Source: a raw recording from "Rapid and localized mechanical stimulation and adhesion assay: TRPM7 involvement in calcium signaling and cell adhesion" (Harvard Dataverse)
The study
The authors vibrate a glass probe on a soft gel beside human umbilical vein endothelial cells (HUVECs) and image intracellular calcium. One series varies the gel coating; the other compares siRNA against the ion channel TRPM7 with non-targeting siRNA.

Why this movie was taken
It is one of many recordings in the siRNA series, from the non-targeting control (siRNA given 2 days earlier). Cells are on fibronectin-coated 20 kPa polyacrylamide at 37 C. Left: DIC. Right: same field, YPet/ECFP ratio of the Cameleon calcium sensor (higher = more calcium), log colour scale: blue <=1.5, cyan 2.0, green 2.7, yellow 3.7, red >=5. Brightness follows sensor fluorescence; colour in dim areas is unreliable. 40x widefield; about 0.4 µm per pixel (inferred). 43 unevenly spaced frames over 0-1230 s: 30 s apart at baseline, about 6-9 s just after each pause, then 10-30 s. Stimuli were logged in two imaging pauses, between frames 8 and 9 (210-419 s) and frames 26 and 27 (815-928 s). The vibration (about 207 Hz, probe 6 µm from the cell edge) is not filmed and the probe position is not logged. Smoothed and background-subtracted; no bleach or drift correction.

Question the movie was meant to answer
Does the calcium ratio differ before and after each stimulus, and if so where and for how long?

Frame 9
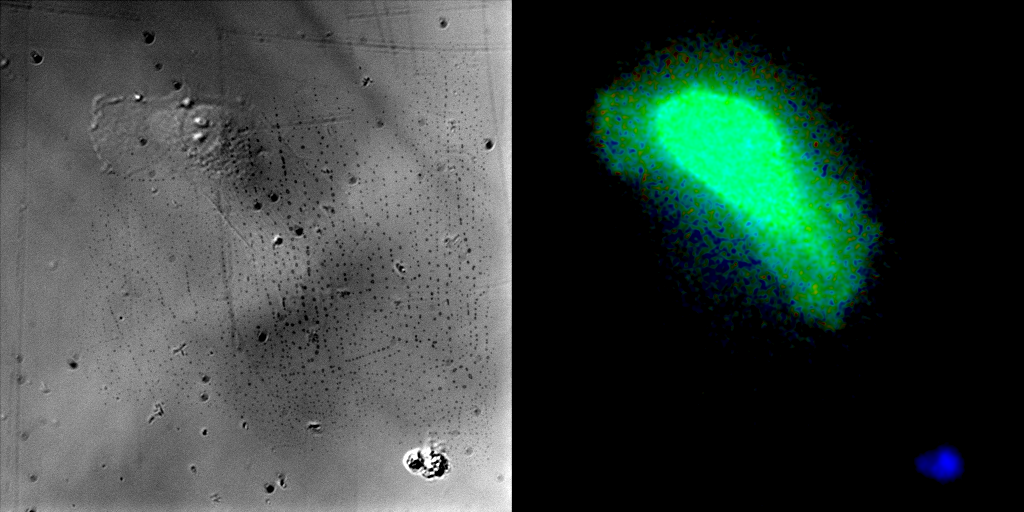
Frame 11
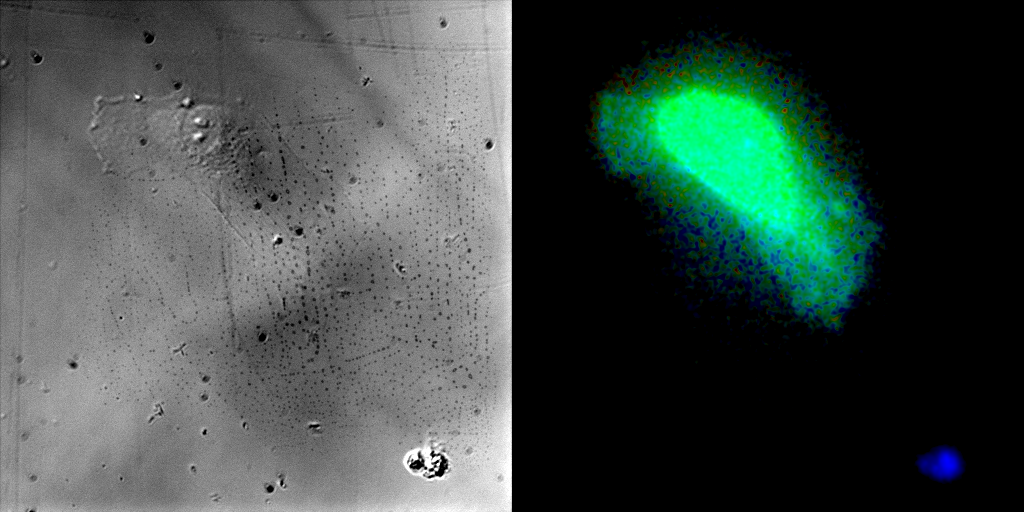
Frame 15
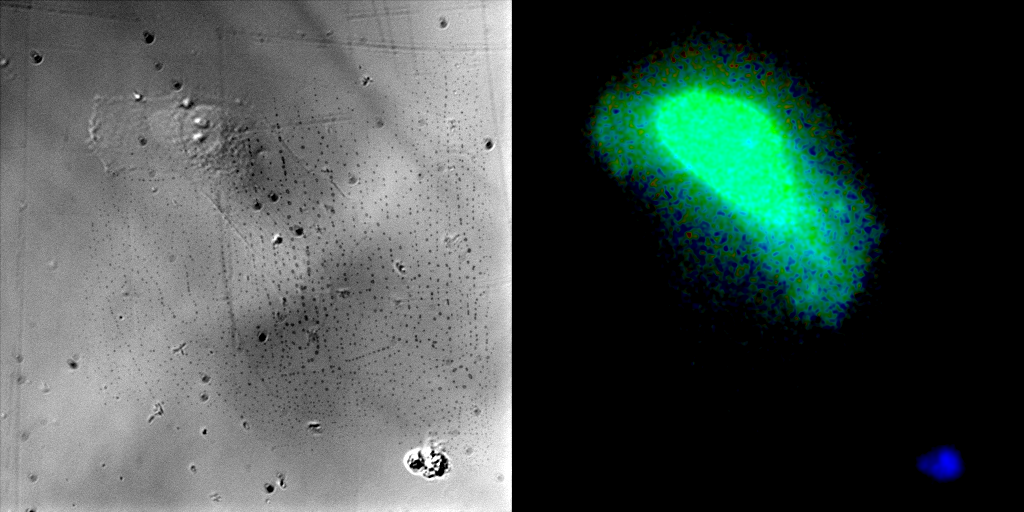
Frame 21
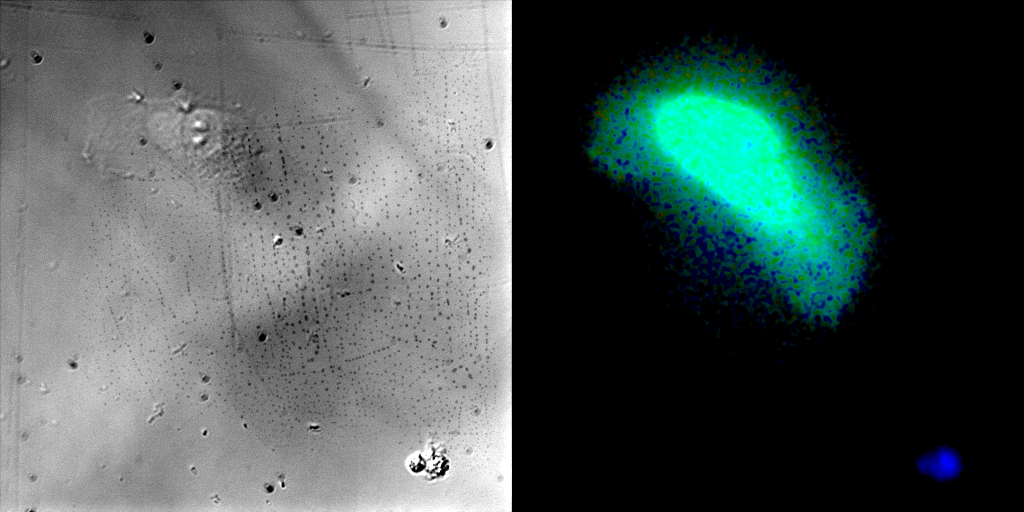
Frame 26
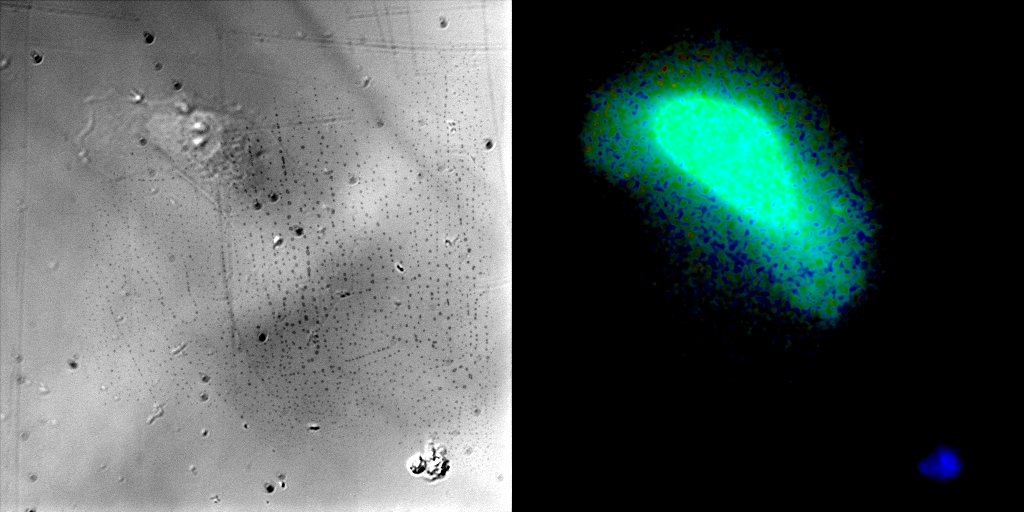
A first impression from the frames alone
Both responses reach their late lamella-side high at nearly the same delay after imaging resumes. Seen: the lamella side is highest at 455 s, 36 s after the first resumption, and at 961 s, 33 s after the second. In both, the extension led when imaging resumed. The pauses differ greatly (209 and 113 s), so the match is not explained by pause length. Inference: the cell may run a repeatable two-stage programme, extension first and far end last, with a stable delay; the first response would then be a weaker version rather than a late sample of the same signal. It is only two events, sampled every 5-10 s, and the first late rise is a single frame.

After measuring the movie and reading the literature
Two similar late calcium peaks, timing match unproven
After each of two nearby vibrations, the far side of one cell had its highest measured calcium about 35 seconds after filming resumed, but two events with a filming gap beside the first peak cannot show that the cell keeps a fixed delay.

The tests this claim needs could not be run: trigger times are not logged, there is no sham pause, and none of the five other movies opened has a second stimulus. The claim of a stable delay therefore rests on two events in one cell.

The observation is real. In 2 of 2 events the lamella side has its highest sampled ratio near 35 s after imaging resumed: 36 s in the first, 33 s in the second. Twelve choices of region and averaging give the same frames. The extension is relatively ahead when imaging resumes, strongly in the second event (1.34x against 1.05x) but only slightly and briefly in the first (1.155x against about 1.08x, level by the next frame).

The timing match is weak. The first late rise is one frame followed by a 30 s gap, so the peak could lie anywhere from 28 to 66 s. The second has a broad top from 19 to 33 s. Uneven sampling alone could give the apparent match.

The two rises also look different: the first holds a level top and then steps up by five noise units, while the second climbs steadily. Against my reading, a dip before the first late rise is not significant (p=0.058), so a single-peaked first response is not excluded.

This cell also made a pulse with no logged stimulus, at 150 s: 14-20% over the whole cell, largest at the lamella end. The later step could be similar. However, one pulse in about 690 unstimulated seconds makes a chance pulse in the relevant 66 s window only about 9% likely, and 0 of 5 other baselines show one. A repeat pulse evoked by the stimulus is more likely than a spontaneous one, but neither was tested.

In other cells, the near end rises first in 4 of 5, so ordered spread is common. Far-end sampled maxima are at 5, 26, 38 and 9 s in those four, noise-limited; the fifth rises everywhere together to 52 s. One TRPM7-siRNA cell, at 38 s, lies near the claimed delay. Since different cells need not share a delay, this spread is only weak evidence against a within-cell programme.

Focus and shift jumps are absent; the size of the first late rise is less secure because it is larger in dim pixels.

The source reports a rise near the probe, weaker with distance, and scores the maximum only. The nearest opened paper, PMC3203865, describes local and whole-cell responses by distance from the probe. What is left as new is the two-event match, which I read as loose agreement rather than a timed programme (about 60%); the programme itself keeps about 10%.

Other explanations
1. Event 1 is a weaker spreading wave like event 2, with similar delay only within tens of seconds (about 20%). For: small extension lead in frame 9; single-peak shape not excluded. Against: the lamella reached its early level by +6 s and stayed there before the step.
2. Fixed-delay two-stage programme (about 10%). For: maxima at +36 and +33 s in 2 of 2 events, robust to region choice; order seen in 4 of 5 other cells; one of them near +38 s. Against: two events only, loose bound, far-end delays from +5 to +52 s across cells (different cells need not share a delay, so this is weak against a within-cell programme).
3. Single-frame measurement error at frame 14 (about 6%). For: one frame, larger in dim pixels. Against: 5 noise units, also in bright pixels, near zero at the extension (2.19 to 2.19), no focus or shift jump.
4. Restarting illumination (about 4%). Against: no common time course after 5 other restarts; frame 6 had no restart. No sham pause was available, so it is not excluded.

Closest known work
PMC3203865 (opened, targeted passages) is the nearest: same group, HUVEC, Cameleon, gel vibration. Same: three regions by distance from the probe, with local and whole-cell responses, the latter depending on channel entry then PLC/IP3 store release. Differs: about 140 Hz horizontal vibration; no delay or repeated-stimulus timing in the passages read. Left as new: only the 33-36 s match in two events of one cell, which is unproven.
PMC4422584 (opened, targeted passages): the source; response weaker with distance.
PMC3531288 (not opened; abstract opening): mechanically started calcium waves between endothelial cells in chains, not within one cell.
Seven title-and-abstract searches gave no report of a fixed within-cell delay.

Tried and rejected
A dip separating two peaks in event 1: not significant (p=0.058), so I withdraw the earlier claim of a clear dip. Spontaneous pulse as the main cause of frame 14: about 9% at the observed rate, so lowered. Cross-cell delay spread as strong evidence: far-end peak times are noise-limited and come from singly stimulated cells, two of them with TRPM7 siRNA. Pixel pattern matching: not discriminating. Drift, focus and identical-frame checks found no matching jump; debris ratio is clipped at 1.5 and is no internal control. The same measurement detects clear ordered spread in frames 27-32, NONTARG-D1-C5 and TRPM7-D2-C3. One script failed on a syntax error and was rerun.
Processing: widefield projection adds out-of-focus light and can blur regional differences; smoothing, spatial averaging and colour clipping limit exact sizes. They would not readily create a one-frame graded rise, and 12 averaging choices give the same maxima. The uneven sampling could produce the apparent timing match.

